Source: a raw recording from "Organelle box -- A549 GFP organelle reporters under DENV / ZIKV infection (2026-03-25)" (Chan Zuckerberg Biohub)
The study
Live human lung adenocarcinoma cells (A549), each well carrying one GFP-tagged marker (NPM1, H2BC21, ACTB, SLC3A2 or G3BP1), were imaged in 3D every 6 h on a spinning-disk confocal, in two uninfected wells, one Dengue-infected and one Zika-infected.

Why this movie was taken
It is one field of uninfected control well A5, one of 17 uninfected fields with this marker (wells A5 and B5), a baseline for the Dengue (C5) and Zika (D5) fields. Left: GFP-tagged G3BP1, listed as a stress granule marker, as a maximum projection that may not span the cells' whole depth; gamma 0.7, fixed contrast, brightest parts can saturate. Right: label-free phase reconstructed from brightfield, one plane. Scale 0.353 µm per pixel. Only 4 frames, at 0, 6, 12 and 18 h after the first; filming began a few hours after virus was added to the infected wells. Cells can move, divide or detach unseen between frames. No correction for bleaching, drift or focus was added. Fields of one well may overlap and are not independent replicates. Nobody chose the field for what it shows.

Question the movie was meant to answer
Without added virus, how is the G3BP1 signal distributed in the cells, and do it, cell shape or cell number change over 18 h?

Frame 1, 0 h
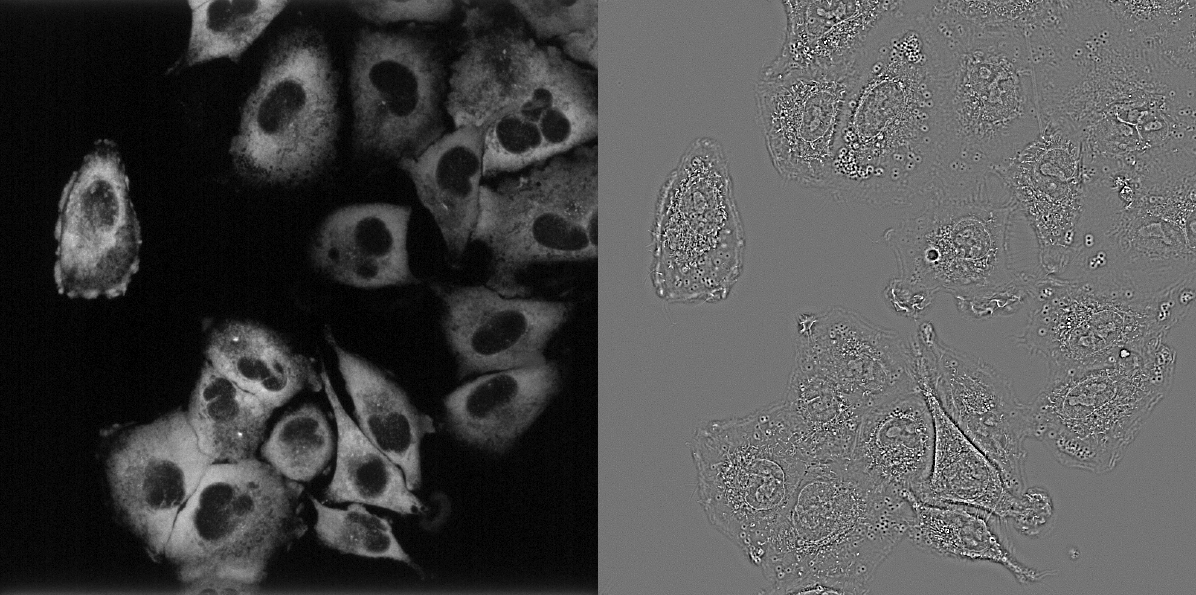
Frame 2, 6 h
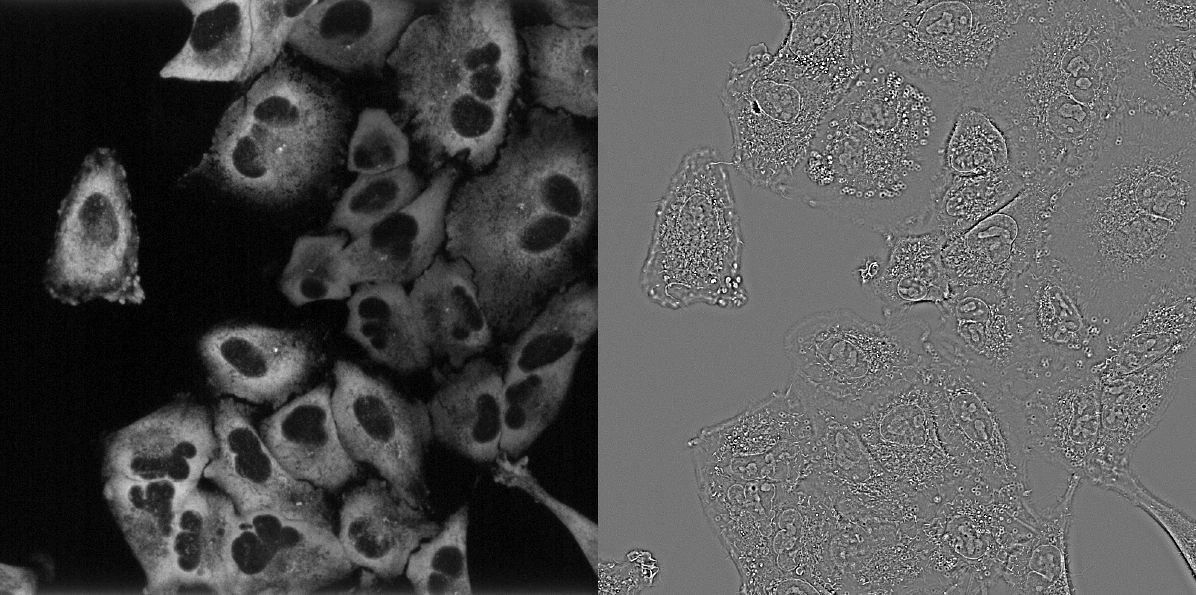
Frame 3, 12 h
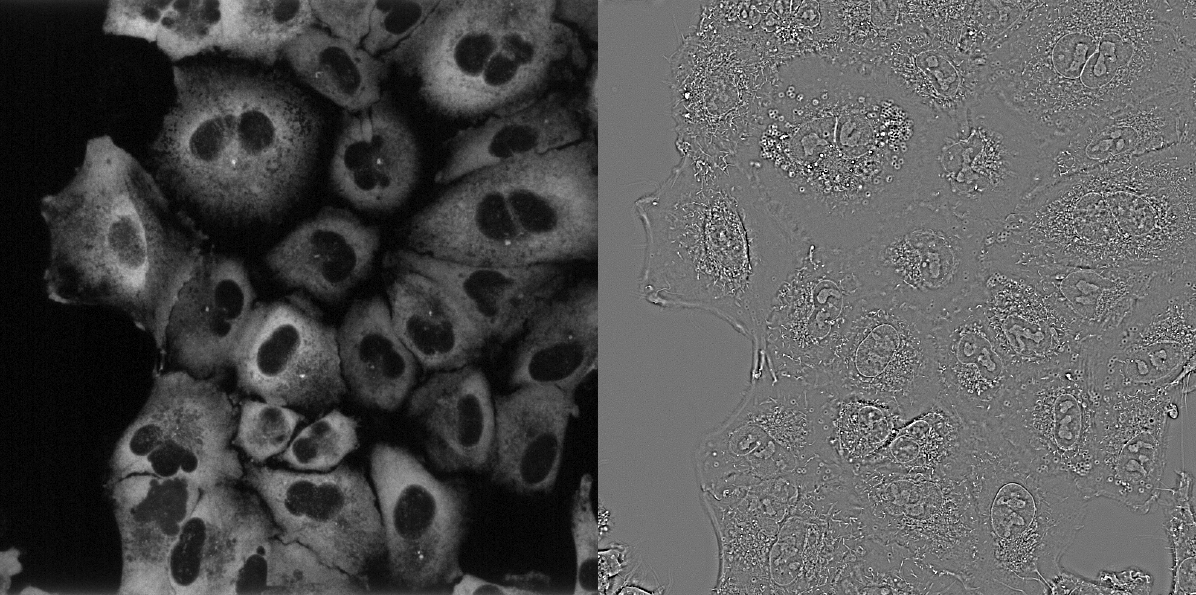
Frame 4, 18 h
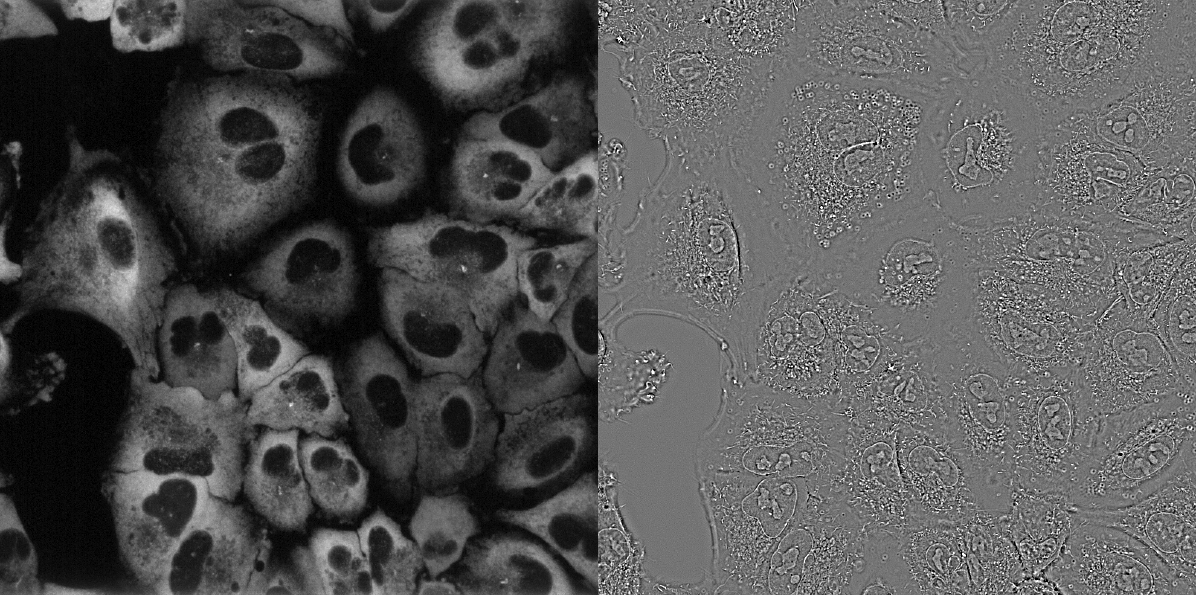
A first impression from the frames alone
A cell goes from one nucleus to two about half its size and stays binucleate for at least 12 h. Frames: the vesicle-rich cell has one G3BP1-poor nucleus of about 210 µm² at 0 h. At 6 h a cell in the same place with the same vesicles has two of about 100 µm² each in one cytoplasm; they enlarge and stay together to 18 h. Inference: it probably divided its nucleus but did not complete cytokinesis. Halving argues against fusion with a neighbour. This would be one visible source of abnormal ploidy in an uninfected baseline.

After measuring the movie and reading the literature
Uninfected lung cancer cell becomes two-nucleated
In one cell of an uninfected control field, a single nucleus was replaced within six unwatched hours by two nuclei of about half its area, which stayed together for at least 12 more hours, most likely because the cell divided its nucleus but failed to split in two.

What cannot be tested comes first: nothing was imaged between 0 and 6 h, and there is no DNA, membrane label or stack. Mitosis, furrow failure and doubled ploidy are therefore inferred, from one cell.

That cell, in an uninfected field, is large and rich in ring-like refractile vesicles (probably lipid droplets; inference). It has a single convex nucleus at 0 h. At 6 h a cell with the same vesicles, in nearly the same place, has two, and keeps both at 12 and 18 h. The first reader's GFP sizes are reproduced: 210 µm², then 100 + 100, 137 + 142, 198 + 174. Phase outlines give larger nuclei, 306, then 176 + 162, 206 + 164, 238 + 243 µm². The difference arises because cytoplasm covers the nuclear edges in the maximum projection. The projection thus exaggerates the halving and creates the kidney shapes at 6 h, but it does not create the second nucleus, which both channels show. Frames are not repeated and saturation is negligible.

The pair appears to share one cytoplasm. Cleft-like dips occur on 1 of 39 lines across it, against 64 of 156 in 12 presumed touching pairs, but two of those pairs gave 0 and 1 of 13, so the test is not decisive. In phase, the line between the nuclei covers only their contact.

The most likely explanation is mitosis without lasting cytokinesis (78%). Each new nucleus has 53-57% of the old area and the two then enlarge together. Fusion with another cell should leave a full-sized nucleus and add much cytoplasm. GFP content did not double, yet it rose 29% while an isolated reference cell rose 6%; this counts somewhat against a closed system. The GFP-negative neighbour is still separate at 6 h. Sister daughters re-joining within the gap cannot be told apart from furrow failure.

No clear conversion was traced in the other movies (0 of 5), though bi- or multinucleate-looking cells occur in all five, infected or not. The end state is ordinary here. One event gives no rate and says nothing about infection or G3BP1.

The record does not mention it. The phenomenon is known: untreated MGC-803 and MCF-7 cells fail cytokinesis spontaneously in about 0.3-0.4%, mouse fibroblasts do so too, and human hepatocytes do so through late furrow regression. Only the cell line is left as new. Half-dark material between the nuclei could be a chromatin bridge but is as well explained by folded cytoplasm.

The practical lesson is that binucleation in infected wells should not be credited to virus without counting controls.

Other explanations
1. Fusion with an unrelated neighbour, about 6%. It would require the original nucleus to shrink from 306 to at most 176 µm² (phase); GFP did not double; the adjacent GFP-negative cell is still separate with its own nucleus at 6 h. The 29% rise is its best support.
2. Replacement by another, already binucleate cell, about 6%. Droplet load, position and GFP level (linear 0.285 to 0.302) match, but 6 h is unwatched.
3. Two overlapping nuclei at 0 h, about 4%. One convex outline in both channels; no stack to settle it.
4. Splitting or lobulation of an interphase nucleus without mitosis, about 4%. Lobed nuclei are common in these fields and half-dark material lies between the nuclei at 6 and 12 h; similar sizes and later growth favour mitosis.
5. Two separate daughters still tightly pressed, about 2%. The phase line spans only the nuclear contact and stops short of the cell edge; the cleft test leans against it but is imperfect.

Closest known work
Nearest, PMC6721694 (passages read): long-term live imaging of MGC-803 and MCF-7; spontaneous cytokinesis failure in untreated controls about 0.3% and 0.4%, spontaneous fusion of cell pairs about 0.2% and 0.4%. Same kind of event in untreated cancer cells; it differs in cell line and in being watched continuously. It cites Shi et al. on HeLa furrow regression with lagging chromosomes (not opened).
PMC13147676 (passages read): mouse embryonic fibroblasts become binucleate spontaneously, over 80% of genome-doubling events by cytokinesis failure. Same event; primary mouse cells.
PMC11090133 (passages read): human hepatocyte organoids; in 5-8% of M phases a mononucleate mother gives one binucleate cell, by late furrow regression. Same outcome, programmed there.
PMC4891019 (passages read): cytokinesis regression after chrysotile in RPE-1 and LC-HK2, e.g. daughters re-joining after 7 h; induced.
PMC5438690, PMC5520019 (openings only): binucleation in spheroids; multinucleation after chromatin bridges under PARP inhibition.
What is left as new: only that this is one A549 cell. No openly licensed paper on spontaneous binucleation in untreated A549 turned up, which is a minor difference.

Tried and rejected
Automatic whole-cell watershed did not outline the cell and was replaced by hand-limited masks. Ring-vesicle template matching found almost nothing even where vesicles are obvious, so it says nothing. Looser nuclear thresholds merged the pair at 12 and 18 h. The first cleft test with few controls looked cleaner than it was; with 12 control pairs, not independently verified as separate cells, it is only moderately discriminating. Kidney-shaped nuclei as a sign of recent telophase were dropped after the phase outlines proved oval. Incidence across fields was not computed: lobed nuclei, no DNA label and 6 h gaps prevent honest counting.

